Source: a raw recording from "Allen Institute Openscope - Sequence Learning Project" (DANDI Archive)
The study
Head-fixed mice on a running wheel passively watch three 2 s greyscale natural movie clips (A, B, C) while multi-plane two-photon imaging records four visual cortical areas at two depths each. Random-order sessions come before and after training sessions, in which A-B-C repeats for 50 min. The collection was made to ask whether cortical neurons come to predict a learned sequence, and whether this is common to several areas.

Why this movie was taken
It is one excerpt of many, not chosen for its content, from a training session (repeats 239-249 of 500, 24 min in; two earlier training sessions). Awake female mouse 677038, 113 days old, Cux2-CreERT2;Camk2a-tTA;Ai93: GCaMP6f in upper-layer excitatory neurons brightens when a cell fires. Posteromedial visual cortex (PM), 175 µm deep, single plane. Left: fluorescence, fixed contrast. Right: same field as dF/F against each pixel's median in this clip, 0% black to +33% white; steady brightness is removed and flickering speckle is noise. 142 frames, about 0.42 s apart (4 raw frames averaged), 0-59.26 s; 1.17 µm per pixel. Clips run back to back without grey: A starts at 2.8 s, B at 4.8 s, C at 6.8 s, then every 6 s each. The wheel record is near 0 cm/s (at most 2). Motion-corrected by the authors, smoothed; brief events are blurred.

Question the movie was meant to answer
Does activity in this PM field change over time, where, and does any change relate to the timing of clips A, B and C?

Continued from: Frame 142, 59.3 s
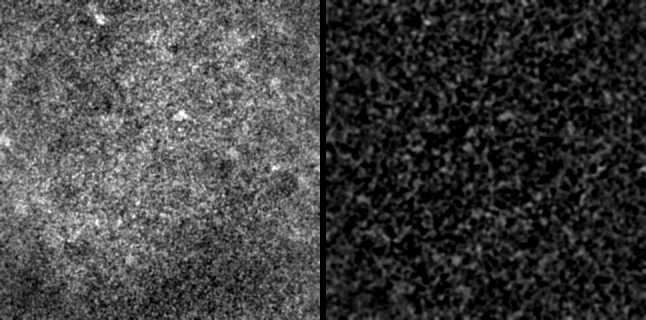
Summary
Layer 2/3 pyramidal neurons in PM combine visual and local input. Spikes let calcium in, GCaMP6f brightens, and the signal fades as calcium is cleared. Over the minute about two dozen soma-sized sites fired above a dim haze, mostly in bursts gone within about a second (for example 15.1, 19.3, 33.6, 37.4-37.8 and 57.6 s). Brief firing is undercounted: in this mouse line even two-spike events are often missed (PMC8060029).

The cell near the top was the most active. It fired around A-to-B changes at 5.0, 10.9, weakly at 16.8, then for over a second from 40.8 and 46.7 s, and once in C at 13.0 s.

The whole field followed a six-second rhythm: low late in A, up in B, with drops before C and late in C. Bright and dim tissue changed by nearly equal amounts. In another session of this mouse with random clip order, each clip kept a similar time course whatever came before it, and grey screens gave a flat signal. Stray screen light is therefore the likely main source.

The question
Yes, in part. Activity changes in scattered single somata, and some of them return to one moment of a clip while skipping many cycles. The upper left-edge cell fired 0.6-1.0 s into five of ten A clips (9.7, 15.6, 33.6, 45.4-45.8, 57.6 s). A cell near the left edge fired at the opening of A (26.9, 39.1, 45.0 s), and the upper-left cell around the B-to-C change. These three exceed what shuffling the cycles' timing produces across the field. Others repeat less strongly: early in C (31.1, 43.3, 49.2 s; 19.3, 55.1 s), about 1 s into C (37.8, 49.6 s), and 0.6-0.9 s into A (21.4, 51.7, 57.6 s). Sparse, well-timed but variable responses are also known for natural movies in primary visual cortex (PMC8397750).

Prediction is not shown. With a fixed order and 0.42 s frames, responses to late A or B content look the same as anticipation.

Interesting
1. The upper-left cell fired as B ended at 0.8, 24.8, 42.9 and 48.8-49.2 s, with faint rises at 6.7 and 13.0 s. In the random-order excerpt, what is probably the same cell fired just after four of the five B clips, two of them followed by grey and one by A. C itself is therefore not needed. Late B content with a delay is the simplest cause, but a learned expectation of C could also survive, because that session followed training. Confidence is moderate to high for the tie to B. Test the cell over whole sessions, from the first training day onward.

2. The left-edge cell also preferred A in random order, mostly when A followed A, with one burst in B. A visual response to A fits better than a place in the sequence. Confidence is moderate; compare A after A, B, C and grey over the full session.

3. The cell near the top fired at successive A-to-B changes, fell silent, fired again in two, then stopped. Its excitability may vary with arousal or local network state. During those two later bursts a thin oblique line brightened beside it (40.8, 46.7 and 47.1 s), probably a dendrite filled with calcium by back-propagating spikes. Confidence is moderate for the dendrite and low for the cause of the on-off pattern. Compare all 500 repeats with pupil size, and image the process faster.

